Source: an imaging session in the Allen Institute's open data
# VIP interneurons favour an empty screen far more in V1 than in area AM

When an hour of flashing pictures ended and the screen stayed grey, the VIP interneurons in this mouse's primary visual cortex raised their calcium signal about tenfold for half a minute, and it stayed high for minutes. The same class of cell in the anteromedial area, watched at the same moment, rose only briefly. Its turn came five minutes later, when a film began. The split also appeared on the scale of a second. Cells in primary cortex responded most when a picture failed to arrive, whereas anteromedial cells gave the most lasting response when a different picture arrived.

VIP cells are often treated as one population that broadcasts running, arousal or reward. Here they differed by area, carried the identity of the picture on the screen, and mostly became quieter when the mouse ran fastest. This comes from 50 cells in one session in one animal, with one small patch standing for each area.

## The circuit and the experiment

VIP cells, named for vasoactive intestinal peptide, are inhibitory neurons whose main targets are other inhibitory neurons, especially somatostatin cells. Somatostatin cells inhibit the dendrites of pyramidal neurons and also inhibit VIP cells in return. Active VIP cells can therefore free pyramidal neurons from inhibition, while strong visual input can tip the contest the other way. In primary visual cortex, VIP cells are known to prefer weak stimuli and to be suppressed by high contrast (Millman and colleagues, 2020, eLife).

The mouse was a five-month-old female whose VIP cells made the calcium indicator GCaMP6f. Four areas were imaged together, about 11 times a second: primary visual cortex (V1, 12 cells) and the lateromedial (LM, 12), anterolateral (AL, 10) and anteromedial (AM, 16) areas. AM is usually placed highest of these in the visual hierarchy. All four were sampled 165 to 180 µm deep, and AL and AM also at 275 µm. Activity is given as ΔF/F, the percentage by which a cell's fluorescence exceeds its resting level. That level drifted, about twofold in a few cells, so the percentages are approximate.

One of eight natural pictures flashed for 0.25 s every 0.75 s, with grey in between, and the mouse earned water by licking when the picture changed. On 190 occasions a flash was left out. Five minutes of grey came before and after the task, and ten showings of a 30 s film closed the session. The pictures belonged to the protocol's "novel" set, but the mouse had already met them in four sessions.

She caught 76% of changes in the first half hour and 46% overall, and licked on 5 of 40 sham changes, when the picture stayed the same. In one lapse of about eleven minutes she missed 58 changes in a row. She ran for 89% of the task, and her median speed was 31 cm/s.

## A missing picture drives V1 and LM much more than AL and AM

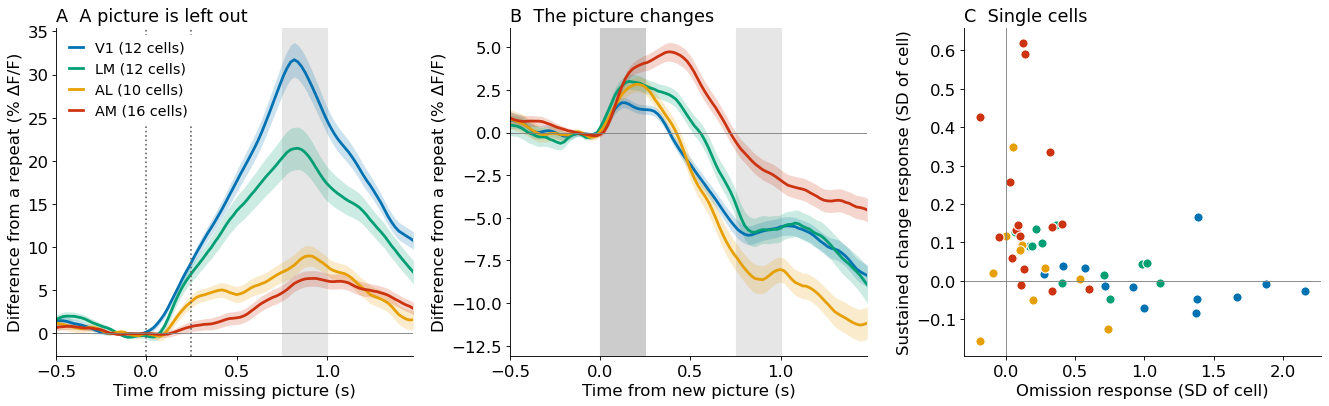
VIP cells in V1, LM and AL crept upward during each grey gap and turned down within about 0.1 s of the next picture's arrival. When that picture was left out, the climb continued (panel A; shaded bars mark pictures). In V1 and LM it peaked at 0.8 s, just after the following flash began. This ramp is the known signature of familiar pictures, whereas novel pictures excite VIP cells directly (Garrett and colleagues, 2020, eLife). By their fifth session, these pictures were being treated as familiar.

The ramp was very unevenly distributed. Measured 0.55 to 0.85 s after the missing flash, against ordinary repeats, it was 27% ΔF/F in V1, 19% in LM, 7% in AL and 4% in AM. It exceeded chance in 12 of 12, 11 of 12, 5 of 10 and 9 of 16 cells, respectively. One cell in AL and one in AM were suppressed instead. Depth does not explain the difference, since the superficial cells averaged only 6% in AM and zero in AL. The sevenfold gap between V1 and AM also remained when each cell was scaled to its own variability. AL's average came mostly from one deep cell that ramped by 49%.

Running speed hardly changed during omissions. Nor did the V1 ramp require the mouse to be performing: while she ran, it was 28% both in the first half hour and during the long lapse. The LM ramp fell from 30% to 13% between those periods, which could reflect engagement, speed or elapsed time.

The probable mechanism is release from inhibition. Each picture recruits inhibitory neurons, plausibly somatostatin cells, and VIP cells recover until the next picture stops them. This requires no prediction, and electrical recordings in the same task likewise found that firing ramps straight through the moment of omission (Nitzan and Buzsáki, 2025, Science Advances). Earlier imaging found little difference between V1 and LM (Najafi and colleagues, 2025, iScience) or between V1 and AL (Garrett and colleagues). The low AL value here disagrees with the latter and may reflect the small sample, or the part of the screen that each patch viewed.

## A change of picture excites briefly everywhere, and for longest in AM

A change of picture added 1.5 to 4% ΔF/F in all four areas within the first 0.3 s (panel B). The rise began within about 0.1 s, well before the typical first lick at 0.41 s. Then the areas parted. Between 0.25 and 0.6 s, AM held a response of 4.2% and LM one of 1.6%, while V1 and AL averaged about zero. This sustained response was present in 11 of 16 AM cells and in just 1 of 12 V1 cells. The strongest AM cell reached 22%. On average, though, AM responded no more to a changed picture than to a missing one.

The AM response was partly visual and partly tied to behaviour. It was 5.3% on detected changes and 2.8% on missed ones, and 1.8% remained when the mouse neither licked nor broke stride. Mistaken licks to an unchanged picture came with only 1 to 1.5%. On missed changes LM responded as much as AM, so AM's lead over LM came from the detected ones.

Cells with large omission ramps tended to have small change responses (panel C; rank correlation −0.49). The trade-off held when the two responses came from separate halves of the data, and also within areas (−0.38), mainly V1 and LM. Nine cells were excited by both events, which suggests a continuum more than two types. A reasonable guess is that each VIP cell receives excitation from pyramidal neurons not yet adapted to the new picture, followed by inhibition. Inhibition would win quickly in V1 and more slowly in AM.

## The larger effect of a change is suppression

After the brief excitation, most cells fell quiet for seconds. Mean activity dropped from 14% just before a change to 8% between 1.5 and 3 s after it. Thirty-eight of the 50 cells were suppressed and one was excited. The fall was deepest after rewarded changes, from 16% to 7%, when the mouse also stopped to drink. After missed changes only 15 cells were reliably suppressed.

Stopping is probably not the whole cause. On 74 missed changes with no licking and steady running, V1 activity still halved, from 9.4% to 4.5%, and needed about eight flashes, or six seconds, to recover. Comparable stretches of repeated pictures showed no fall. However, the 13 sham changes with equally steady running showed a similar dip, so the purely visual part is less certain than the overall suppression. If it is real, a fresh picture may recruit stronger inhibition, which then weakens with repetition.

Water itself recruited almost nothing. Only one cell, in AM, was more active after rewarded than after missed changes, while 26 were less active. Reward excites most VIP cells across the cortex during early learning of an auditory task (Szadai and colleagues, 2022, eLife). An expected reward in a practised animal may act differently, or the loss of running drive may mask it.

Activity before a change also foretold the outcome a little. LM cells averaged 19% before detections and 11% before misses, partly because misses clustered in inattentive stretches. A weak relation survived allowance for speed, pupil size, picture and time in the session (correlation 0.21 in LM, 0.16 in V1 and AM, none in AL). Activity also tended to be higher before mistaken licks, so it may mark readiness to respond more than better vision.

## Grey screen releases V1, and a film excites mainly on its first showing

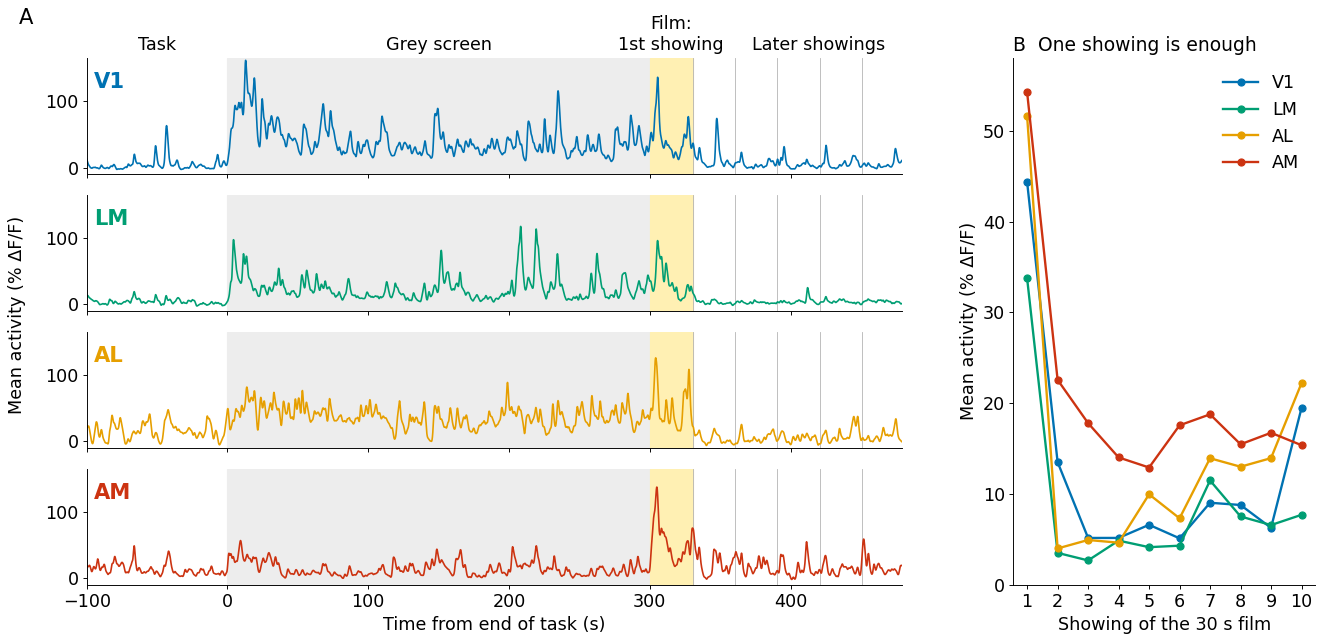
The end of the task acted like an omission that never ended. V1 cells rose from 8% in the last five minutes of the task to 83% in the first 30 s of grey, peaking about 13 s after the last picture. They still averaged 35% in the final two minutes of grey. LM and AL also stayed elevated. AM went from 15% to 30% and then returned to 13%. The V1 rise persisted at matched running speed. V1 and LM had also been more active in the grey period before the task than during it, while AM had not.

Cells with bigger omission ramps gained more from the long grey period (rank correlation 0.59). This supports the view that the ramp is the first second of a release that can last minutes.

The film lifted AM from the least active area to the most active, just ahead of AL. AM jumped from 13% to 54% during the first showing, with 14 of 16 cells rising, whereas V1 moved only from 35% to 44%. Then activity collapsed everywhere. The average over all cells was 46% on the first showing, 12% on the second, and between 8% and 16% on the remaining eight. Thirty-eight cells were most active on the first showing, where chance would give five. On later showings V1, LM and AL lay far below their grey-screen levels and AM did not. Cells with larger change responses in the task favoured the repeated film over grey (rank correlation 0.59).

The mouse ran faster during the first showing, but matching speed and scene left the difference intact, at 48% against 9%. Her pupil was under 2% wider than on the second showing and 4% wider than on the rest. Activity was already fading within the first showing, from 72% in the opening five seconds to 24% just past the middle. Yet its last five seconds still drew about five times the activity that the same scene drew later, and ten seconds into the second showing the excess was gone.

One guess is that VIP cells are sensitive to whether a scene has been seen in the last minute or so. The film is a routine part of these sessions, so this would be recency, not lifelong novelty. There was only one first showing, however, and a passing state of alertness after five minutes of grey cannot be excluded.

## The level between flashes identifies the picture

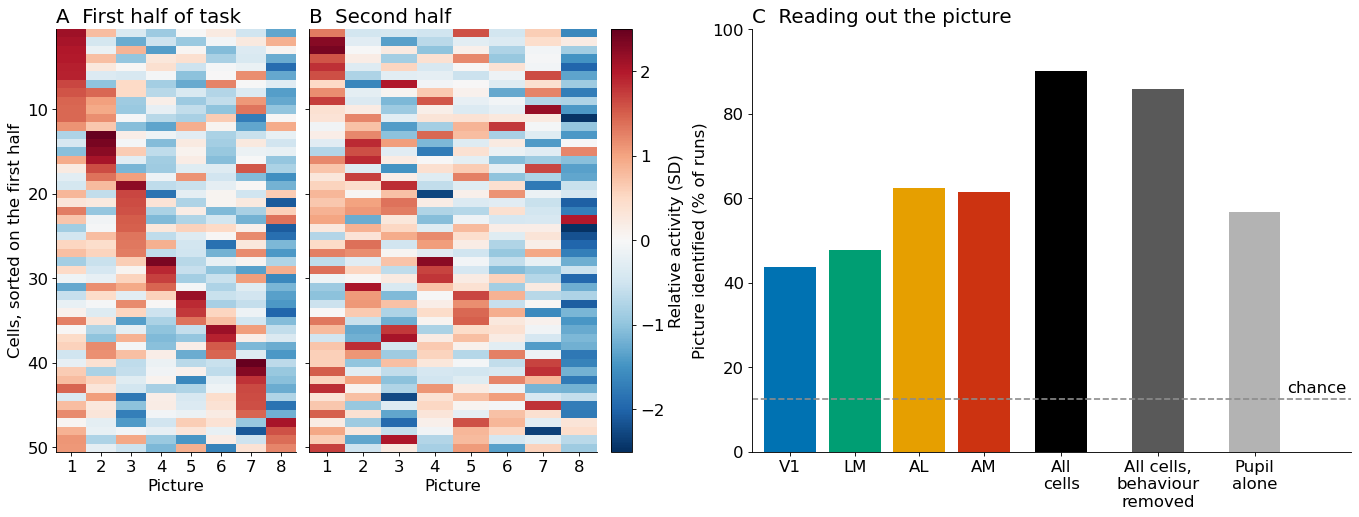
Although pictures mostly suppressed these cells, they did not suppress them equally. In 48 of 50 cells, activity during a run of repeats depended on which picture was repeating, after allowing for running, pupil size, licking and slow drift. Preferences were fairly stable between the two halves of the hour (panels A and B; median correlation 0.66). With best and worst pictures chosen in one half and measured in the other, the median activity was 17% for the best and 4% for the worst. Each of the eight pictures was the favourite of at least three cells.

Together, the 50 cells identified the picture in 89% of held-out runs of repeats, where chance is 12.5% (panel C). That figure uses only the grey gaps, free of picture light. A single gap gave 69%, and single areas gave roughly 45 to 65% of runs. The pupil reacted differently to each picture and alone identified 57%, but the cells still gave 86% after allowing for pupil, gaze, running and licking. Subtracting all of the surrounding tissue's fluorescence also left 86%.

The omission ramp was less specific, though not blind to the picture. All ramps together identified the missing picture 25% of the time, twice chance, against about half for an equal number of ordinary gaps. The cells thus seem to carry a picture-specific level with a more generic ramp on top.

This need not be memory, since calcium signals outlast the spikes that cause them. More probably, each picture sets a different balance of local excitation and inhibition on each cell. The relief that VIP cells give to pyramidal neurons would then vary with the scene.

## Moderate running drives the cells more than fast running

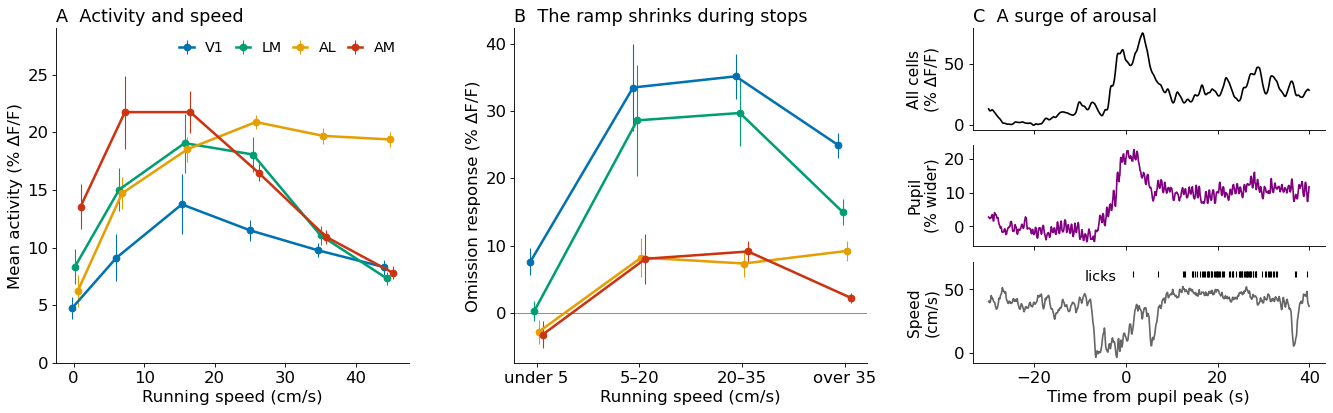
VIP activity is known to correlate positively with running (Dipoppa and colleagues, 2018, Neuron). This mouse showed the expected rise from standing to moving, in 29 cells, but she also ran fast enough to reveal a downturn (panel A). Away from licking, LM cells averaged 8% during her scarce rests, 19% at 10 to 25 cm/s and 7% above 40 cm/s. AM cells gave 14%, 19% and 8%, and V1 cells 5%, 13% and 8%. Only AL rose and stayed high, at 6%, 20% and 19%.

In all, 31 cells were reliably less active at high than at moderate speed, and one was more active. The downturn appeared in both halves of the task, and it survived allowance for pupil size and sideways brain movement. On the grey screen after the task it persisted in LM and AM but hardly in V1. Large calcium transients became rarer while the floor of fluorescence barely moved, which argues against cells slipping out of focus.

Movement also seemed to gate the omission ramp (panel B). On the 24 omissions that fell during stops, the ramp was 8% in V1 and absent in LM, against 29% and 21% above 20 cm/s. Most stops involved licking, but the seven that did not gave a similarly small V1 ramp of 10%. Removing inhibition apparently does little unless some other input is pushing the cells to fire.

That input may have more to do with alertness than with speed. Three times, the mouse slowed abruptly while her pupil widened by 21 to 29%. Two of these episodes coincided with the strongest ten-second activations of the whole task, when the population rose from 9% to 41% and from 7% to 49%. The latter came near the end of the long lapse and was followed by a burst of licking (panel C). The remaining episode, with the greatest dilation and a full stop, recruited mainly AM and not V1. Pupil dilation tracks noradrenaline and acetylcholine input to cortex (Reimer and colleagues, 2016, Nature Communications), which makes these transmitters candidates. One guess is that fast, even running was an automatic state for this mouse, with less of that drive.

## Large events are rare and shared with neighbours

The smooth averages above were built from sporadic events. The median cell produced 1.4 transients larger than 50% ΔF/F per minute, with a range of 0.1 to 7.4 across cells, and spent 3% of the task above that level. A typical transient peaked at 93% and lasted 1.2 s at half height. The largest one in a hundred reached about 450% or more. These are probably bursts of spikes, with sparser firing going unresolved.

Even the omission response was intermittent. A typical V1 cell clearly responded to 43% of omissions and a typical LM cell to 14%. In LM, the strongest tenth of omissions supplied 47% of the summed response.

Cells tended to burst together. Ten or more were strongly active at once for 4.5% of the task, against 0.04% when their records were shifted in time relative to one another. Stimuli and measured behaviour predicted only 13% of the median cell's variance in held-out data. The unexplained remainder was correlated at 0.20 between cells in the same area and depth, most strongly in V1 and LM, and at 0.08 between areas. Depth mattered little: in AL and AM, cells at the same depth gave 0.16 and cells at different depths 0.12.

Shared input from nearby pyramidal neurons is the simplest explanation. Some VIP cells also excite one another with acetylcholine (Granger and colleagues, 2020, eLife), which could amplify a local burst. Neither somatostatin nor pyramidal cells were recorded here, so the effect on the rest of the circuit is an inference. If the usual wiring applies, disinhibition in this cortex came in partly local episodes about a second long, favoured by the absence of a picture far more in V1 than in AM.

